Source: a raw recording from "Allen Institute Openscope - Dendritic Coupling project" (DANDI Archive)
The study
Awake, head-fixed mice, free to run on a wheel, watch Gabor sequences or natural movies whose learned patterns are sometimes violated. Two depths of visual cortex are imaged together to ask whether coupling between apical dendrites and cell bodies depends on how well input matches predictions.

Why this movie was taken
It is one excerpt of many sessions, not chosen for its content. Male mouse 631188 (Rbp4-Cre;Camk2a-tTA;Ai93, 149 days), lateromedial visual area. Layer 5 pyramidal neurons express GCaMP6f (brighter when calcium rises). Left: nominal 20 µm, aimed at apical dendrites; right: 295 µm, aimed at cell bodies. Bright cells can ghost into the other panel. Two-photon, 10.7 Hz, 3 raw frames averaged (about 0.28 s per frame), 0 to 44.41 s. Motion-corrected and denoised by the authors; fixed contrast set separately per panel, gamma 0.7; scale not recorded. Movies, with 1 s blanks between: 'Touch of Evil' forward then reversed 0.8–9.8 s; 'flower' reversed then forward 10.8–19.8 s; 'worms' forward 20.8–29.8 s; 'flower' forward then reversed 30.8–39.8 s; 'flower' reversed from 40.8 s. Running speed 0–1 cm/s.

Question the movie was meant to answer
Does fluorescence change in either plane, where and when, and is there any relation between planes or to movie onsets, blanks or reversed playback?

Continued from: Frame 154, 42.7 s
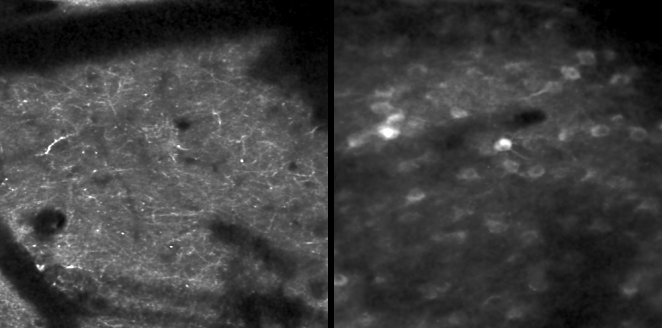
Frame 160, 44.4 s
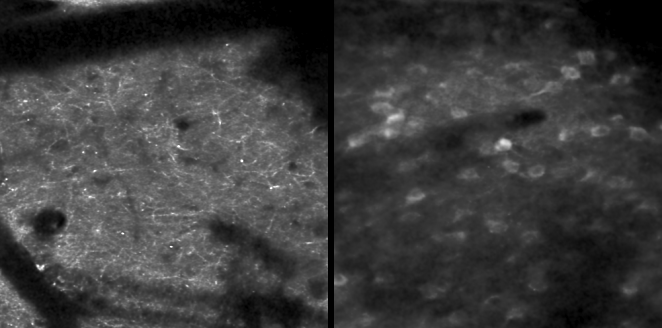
The paired event ends sooner in the tuft than in the soma. The tuft branch weakens by 43.0 s and is largely dark by 43.3 s, whereas the clustered soma still saturates at 43.0 s and then fades steadily, remaining clearly above its resting level at 44.4 s. A ghost should follow its source, so this mismatch further weakens the crosstalk reading. It fits one neuron, since calcium signals in layer 5 dendrites are faster than in somata (PMC6974354), but shared input to two cells is not excluded.

The process near the corner vessel also goes dark by 43.3 s. A short segment to the side brightens at 43.0–43.3 s and a neighbouring one at 44.4 s, with no new somatic burst. The vessel-side soma is back near its resting level.

Over the whole recording, both planes show sparse, brief activity with partial overlap. A few tuft processes repeated their match with one soma, best for this pair at 32.1 and 42.7 s, but no trunk was traced. Onsets, blanks and presumed reversals evoked no consistent population response; one or two presentations of each condition cannot rule out selective responses in single cells.

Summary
Layer 5 pyramidal neurons collect largely local and feedforward input near the soma and feedback input in the apical tuft. Back-propagating spikes and dendritic calcium spikes can link the two compartments. Here, activity stayed sparse: a few somata fired at a time, probably in short spike bursts, while most held steady. The soma beside the vessel stayed bright throughout and had four strong transients, starting near 14.8, 18.4, 33.8 and 40.8 s, all of which lit its proximal dendrites.

Tuft segments flashed singly or in groups, most clearly at 6.4, 8.1, 15.1, 16.8–17.3, 27.7–28.8 and 40.8–41.1 s. One long process brightened faintly from about 25 s and jumped at 27.7 s, suggesting regenerative dendritic activity or back-propagating spikes. Overlap between planes varied, but two matches recurred. A tuft branch and the clustered soma beneath it brightened together at 32.1 and again at 42.7 s, and neither had a strong event at any other time. A process beyond the corner vessel flashed with the vessel-side soma at 15.1, 18.7 and 41.1 s, though not at 33.8 s. By 44.4 s most cells were near baseline.

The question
The movie answers this partly. Fluorescence clearly changes in both planes, in scattered somata and dendrites: compare 14.5 with 15.1 s and 16.8 s (both planes), 27.4 with 27.9 s (tuft) and 35.5 with 36.0 s (an upper-edge soma). The planes often change together; the timing of tuft and somatic events overlapped more than expected by chance. The repeated pair at 32.1 and 42.7 s is the best candidate for one neuron, but no trunk connects it, so coupling within a neuron is not shown. Overall background also drifts together in both planes, in part even over the dark vessel, so that shared drift need not be neuronal. The central tuft glow is probably a ghost of the vessel-side soma.

No consistent population response followed onsets, blanks or presumed reversals. A few cells fired soon after the 'worms' onset at 20.8 s, but almost nothing followed the 30.8 s onset. The somatic bursts around the 29.8 s blank began before it, and the tuft activity at the 40.8 s onset began at 40.5 s, in the blank. Too few repeats exist to exclude selective responses or test prediction violation.

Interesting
1. The vessel-side soma burst about 3 s into both presumed forward 'flower' passages (18.4 and 33.8 s). It may prefer particular content. Confidence is low: two matches, and bursts at 14.8 and 40.8 s do not fit. Many randomised repeats, with running and pupil tracking, would test this.

2. Tuft processes repeated their match with one soma: the branch above the clustered soma in both of its events, the corner process in three of the vessel-side soma's four bursts. They could be branches of those cells; in primary visual cortex almost all tuft events also appear in the soma, while about 40% of somatic events do not reach the tuft (PMC6974354), which would fit the missing response at 33.8 s. The repeats are clear, the anatomy is not, and shared input is possible. Tracing the trunk through a depth stack would decide.

3. Several separated tuft branches rose together at 27.7–28.2 s while most somata were quiet. They could be one neuron's tuft undergoing a dendritic spike, with its soma outside the field, or several neurons sharing feedback. The co-activity is fairly certain, its source is not. Sparse labelling with fast volumetric imaging of tuft, trunk and soma would separate these, and silencing feedback axons would test the drive.

